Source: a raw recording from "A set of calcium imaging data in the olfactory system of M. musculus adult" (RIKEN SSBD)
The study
In vivo two-photon GCaMP imaging at several levels of the adult mouse olfactory system (sensory neurons, their glomerular axon terminals, mitral/tufted cells), comparing activity during nasal airflow and during odors at several dilutions.

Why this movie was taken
It is one of many trials in an odor series, not chosen for what it shows. The mouse is tracheotomized, with artificial sniffing, one cycle per 0.6 s (inferred). GCaMP3 reports calcium in olfactory bulb mitral/tufted cells, probably dendrites in glomeruli (inferred). Odor: ethyl hexanoate 1:100 (from the file label), for 12 s. Onset at about 55 s is inferred from signal timing in sampled trials of the series, so the odor would end near 67 s; no stimulus or sniff trace exists. Both panels show the same 390 x 24 µm strip, 0.66 µm per displayed pixel. Top: fluorescence, lightly smoothed. Bottom: dF/F against the 48-53 s mean, 4 µm blur: black no change, red +30%, yellow +80%, white +150% or more, blue -25%, cyan -50%. 284 frames, 0.098 s apart (each the mean of 3 scans), cover 48.0-75.9 s of an 81 s recording. Detector offset, motion and bleaching are uncorrected, so drift or focus shifts can mimic dF/F changes.

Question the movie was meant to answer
Does calcium in these mitral/tufted structures change around the odor exposure, and if so where, when and in which direction?

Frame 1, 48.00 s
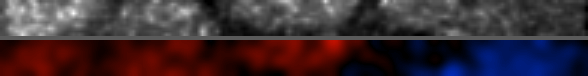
The strip most likely crosses several olfactory bulb glomeruli. GCaMP3 fills textured patches roughly 60-130 µm wide, the usual size of mouse glomeruli, and the darker gaps between them are probably periglomerular cell bodies, which lack the sensor, or vessels. In each glomerulus, sensory axons sharing one odorant receptor release glutamate onto the apical tufts of mitral and tufted cells. Calcium enters the tufts through glutamate receptors and voltage-gated channels, including when spikes travel back from the soma. Periglomerular and short-axon cells inhibit within and between glomeruli, so an odor can excite some tufts and suppress others. Here a pump draws air through the nose every 0.6 s, and ethyl hexanoate, a fruity ester, should arrive near 55 s.

The system is now at pre-odor baseline, but not silent. Tufts in three brighter patches sit slightly above their own 48-53 s mean, while the dimmer tissue beyond the last dark gap sits slightly below. Airflow alone can drive sensory neurons, in part mechanically, and glomeruli often follow the sniff at different phases, so this split may be one moment of that rhythm. Slow drift or a focus tilt could produce the same pattern; a reversal within a sniff cycle would favor the rhythm.

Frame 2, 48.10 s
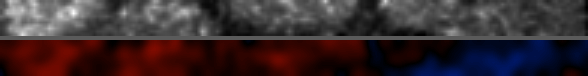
The tufts stay at pre-odor baseline, and the split noted at 48.00 s persists: the first two patches hold about 10% above their 48-53 s mean, and the farthest of the dimmer tissue beyond the last dark gap is about 5% below. Two successive frames share it, so it is more than single-frame noise. Only about a sixth of a sniff cycle has passed, too little to separate an airflow rhythm from slow drift or a focus tilt.

The third patch is already coming down, from about +12% to +7%, most clearly in a small spot at its far edge next to the dark gap. GCaMP3 itself lets go of calcium with a half-time of about 0.13 s at body temperature (PMC4630588), so a drop of a few percent in 0.1 s may be tufts in this patch clearing calcium slightly ahead of the others. Photon noise probably exaggerates the fall in so small a spot.

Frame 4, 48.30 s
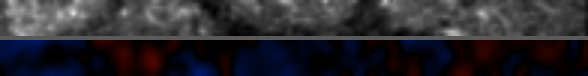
The raised signal in the three brighter patches is gone within about 0.2 s, and the split between them and the dimmer tissue has broken up. The third patch and the dimmer tissue return close to their means first, while the first two patches stay raised; about 0.1 s later the first patch is slightly below its mean, and the second keeps only a small raised core. All these deviations are modest, so this is still pre-odor baseline.

This speed argues against the slow drift suggested earlier. Tufts following the airflow at different phases would fit the staggered order, and losing about 10% of the signal in 0.2 s is within reach of GCaMP3, whose own half-time for releasing calcium is about 0.13 s at body temperature (PMC4630588). A small structure at the strip's edge, just past the last dark gap, brightens together with the dimmer tissue, so it probably belongs to the same dendrites. Brain movement from heartbeat or breathing remains possible. A return of the split every 0.6 s would favor the sniff rhythm.

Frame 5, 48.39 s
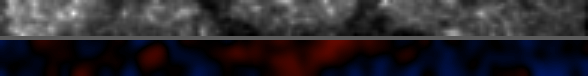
The mitral/tufted tufts remain at pre-odor baseline, and no glomerulus shows a clear calcium response. The third patch turns around first, going from slightly below its mean to about 5% above it within 0.1 s, most strongly toward its far edge and into the neighbouring dark gap. The first two patches only reach their means, so this patch may be leading the others into a new rise, as it led them down at 48.10 s.

Tufts answering the next pumped airflow could do this, since GCaMP3 can rise within 0.1 s when tufts fire. A single step this small could also be photon noise, especially near the gap, where low resting fluorescence makes dF/F noisy. The farthest of the dimmer tissue and the small structure past the last gap dip as the third patch climbs, so their activity may run on an opposite phase, although tissue movement could do the same. The small raised core in the second patch is fading, so it shows no separate lasting tuft signal.

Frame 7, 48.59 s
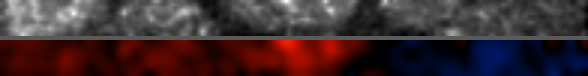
Tufts in the three brighter patches are probably taking up calcium together, on the rhythm of the pumped airflow. The third patch, already modestly raised at 48.39 s, leads and climbs over about 0.2 s to roughly +30% at its brightest strands, about +17% as a whole. The first two patches follow more weakly, to about +8%, and the second patch's core is now lost in a patch-wide rise. The farthest of the dimmer tissue stays about 5% below its mean.

The full split has thus returned about 0.6 s after 48.00 s, one sniff cycle. Clean air can drive sensory neurons and, through them, these tufts, well before the expected odor. The dimmer tissue may follow another phase or be inhibited. One repeat is thin evidence, though: bright strands keep their places, arguing against a large sideways shift, but a focus tilt in time with breathing or the pump is not excluded by a single cycle.

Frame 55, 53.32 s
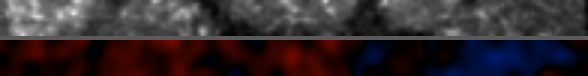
Before odor, the mitral/tufted tufts pulse steadily with the pumped airflow. Since 48.59 s about eight waves have passed, 0.60 s apart: the first three patches swing by roughly 4-7% either side of their means, the third slightly ahead of the first. The farthest tissue swings by about 5% but peaks roughly 0.2 s after the first patch, nearly out of step, which produces the recurring split. No glomerulus shows a lasting change about 1.7 s before the expected odor.

In anesthetized mice without odor, sensory terminals and most tufted cells show such sniff-locked calcium, and tufted and mitral cells prefer different phases (PMC7378796). Different mixes of these dendrites, or different sensory timing, could explain the opposition. The unit just past the last dark gap barely shares the rhythm although it lies between tissues that do; instead it rises alone to about +10% from 48.9 to 49.4 s, probably a spontaneous calcium event. A rocking brain should move this unit too, so airflow-driven activity is the better reading, although a small movement component is possible.

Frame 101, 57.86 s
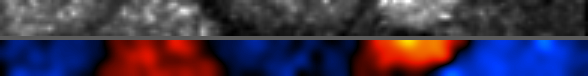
Ethyl hexanoate has probably reached the nose, because at 55.0 s calcium leaps in tufts of the unit just past the last dark gap, a field about 60 µm wide: it gains about 70% in 0.3 s and nearly doubles by 56 s. It then sags within a second to a ripple between about 45 and 70%, still far above baseline. The other units respond in their own ways. The first patch bursts with the first sniffs, peaking near +40% at 55.9 s, then falls below its mean by about 57.3 s while still pulsing. The second patch adds a burst with each sniff, lately swinging from about 5 to 37% in 0.3 s. The third drops about 5% below its mean.

The farthest tissue briefly rises about 15%, then within a second sinks to about 20% below its mean and nearly stops pulsing. Tufts that follow airflow before odor have calcium to lose, so this probably means their sniff drive is cut. Lateral inhibition could act on the tufts or on sensory terminals; in other work, tuft suppression nearly always came with reduced glutamate input (PMC8059884). The sharp, opposite changes do not fit a focus tilt.

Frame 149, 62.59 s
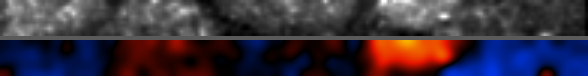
Seven to eight seconds after the expected onset, mitral/tufted tufts still show the same map of excitation and suppression, but excitation is weakening. The unit past the last dark gap has rippled with the sniffs on a raised level, peaking near 70% until about 60 s, then sagging to 26% near 60.9 s and regaining only about 60% at its latest peaks. Odor-laden sniffs are probably adding calcium bursts to a sustained level. The second patch reached its strongest burst, near +50%, at 59.4 s, but since about 61 s peaks near 20%. Receptor adaptation or presynaptic inhibition of sensory terminals could explain both declines.

The first patch keeps pulsing with each sniff around a lowered level, from about 15% below its mean to just under it, so its airflow drive survives. The third has climbed back to swing about its mean. The farthest tissue stays about 15-20% down with little pulse, as sustained loss of sniff drive would give. One small spot within it brightens toward its mean while the tissue around it stays dark, probably a single dendrite or cell rather than a drift of the whole region.

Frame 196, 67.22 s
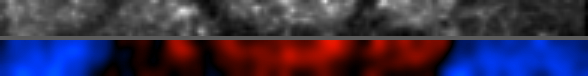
Around the expected odor end, the ethyl hexanoate map is being redrawn. The unit past the last dark gap rippled between about 21 and 56% with the sniffs until 66.1 s, then fell to 8% by 66.9 s, skipping its usual upswing; it has regained only about 14%. The second patch still pulsed near 66.6 s, more weakly, so the odor may be thinning rather than gone at once, with the most excited unit failing first through adaptation or presynaptic inhibition.

The first patch, which pulsed up to or slightly above its mean with most recent sniffs, falls over 0.6 s from about +4% to 22% below and misses its next pulse. The third patch had pulsed increasingly strongly since 63 s and now reaches about +17%. Its pulse shows that airflow-linked drive continues, so the first patch is probably being inhibited, or its sensory input silenced, rather than losing airflow. The farthest tissue remains about 19% down. Bright strands stay in place, arguing against sideways shift, and one cycle cannot by itself establish an odor-off response.

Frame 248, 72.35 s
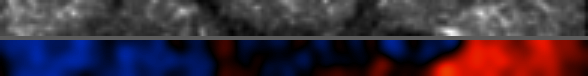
About 5 s after the expected odor end, the ethyl hexanoate map has collapsed, and its most suppressed tissue has reversed. The unit past the last dark gap lost its excitation by 67.6 s and has stayed about 5% below its mean. The first patch lay about 23% down and nearly without a pulse for about a second after 67.3 s; its sniff pulses then grew back as its level climbed, and it now swings from about its mean to 12% below. The third patch did the opposite, pulsing up to about +28% at 68.4 s and above +20% until 69.6 s before settling near its mean. Its pulses show airflow continuing, so the first patch's silence was probably inhibition or silenced sensory input, an off-response.

The farthest tissue began to recover near 68 s, crossed its mean near 69 s and now swings from about 6 to 21% above it, pulsing again. Release from inhibition or returning sensory drive could load its tufts. A small structure bordering it has followed it both down and up, so it probably belongs to the same tufts and is not separate evidence for a focus shift.

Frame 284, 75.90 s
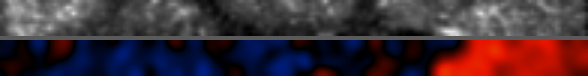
About 9 s after the expected odor end, most tufts have returned to fluctuating with the airflow near their pre-odor means, but the farthest tissue has not. It stays above baseline for the whole cycle, easing from about 24% to 16% and climbing back. Such persistence makes the brief rebound firing familiar from other neurons less likely; lasting release from inhibition or stronger sensory drive fits better. The border structure stays bright with it, as expected of the same tufts, while the adjoining unit, once the most excited, stays slightly below its mean, so no uniform change of focus can explain the difference. A very local focus change cannot be excluded.

The first patch has recovered its pulse and level: it rises from near its mean to about +12%, after +19% a cycle earlier, then returns. The second peaks slightly earlier and falls back below its mean. The farthest tissue is again lowest close to their peak, as before odor. The restored opposite phases fit airflow-locked tufts, since falls of about 10% in 0.2 s are within the speed of GCaMP3. The odor-period excitation has ended, and the farthest tissue, no longer suppressed, has overshot.

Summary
In olfactory bulb glomeruli, sensory axons excite mitral/tufted tufts while local interneurons inhibit them; GCaMP3 reports the calcium that results. From 48 to about 55 s, tufts in the first three patches pulsed by about 4-7% every 0.60 s, with the pumped airflow, and the farthest tissue pulsed about 0.2 s later, nearly out of step. The unit just past the last dark gap barely pulsed. At 55.0 s it leapt to about +70% within 0.3 s, neared +100% around 56 s, then sagged unevenly, with sniff-sized ripples, to a mean near 40%. It collapsed from about 66.2 s and was at baseline by 67.6 s.

The second patch burst with each sniff, up to about +50% at 59.4 s and near 20% later. The first patch peaked near +40% with the second sniff, fell below its mean by about 57.3 s while still pulsing, then dropped about 23% and nearly lost its pulse for about a second after odor. The third dipped about 5% at onset and pulsed strongly afterward. The farthest tissue rose about 15% for two sniffs, lay 15-20% below its mean with little pulse until about 68 s, then overshot to about 20% above.

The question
Yes, with different directions in different units. Calcium rises clearly in the unit past the last gap and, sniff by sniff, in the second patch. The first patch and the farthest tissue are excited briefly, then suppressed, and the first patch shows a further drop when odor ends. Three more trials of this odor in the same field repeat these signs and times, although the unit's sustained level varies (about 25-50%) and its end shifts by about half a second. One trial was in a slightly different focal plane, so drift or focus alone is unlikely. Odor timing is inferred from similar signals, and without air-only or other-odor trials the responses are tied to the stimulus period, not proven specific to ethyl hexanoate.

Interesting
1. Neighbouring units respond oppositely, across about 10-16 µm, and the suppressed one also loses its sniff pulse. I am confident in the contrast, less in its cause. In other work tuft suppression nearly always came with reduced glutamate input (PMC8059884), favoring weaker sensory release over direct inhibition of tufts. Imaging glutamate and calcium together, with silencing of periglomerular or short-axon cells, would test this.

2. The excited unit peaks within about a second, sags, then ends promptly. Receptor adaptation or presynaptic inhibition could cause the sag; after a 30 s odor, weaker glomerular responses were traced to sensory neurons (PMC4585128). I am confident in the time course, not the mechanism. Imaging sensory terminals and tufts together, with an odor-concentration trace and GABA-B blockade, would separate these and uneven delivery.

3. Two units carry an after-effect: the first patch nearly loses its pulse just after odor while the third pulses harder, and the farthest tissue stays about 20% above its mean to the end. Continued pulsing in the third patch shows that airflow-linked drive goes on. Off-inhibition and prolonged disinhibition are guesses. Longer recordings with a calcium-insensitive reference, and trials with airflow paused, would test whether the overshoot is neural and airflow-dependent.

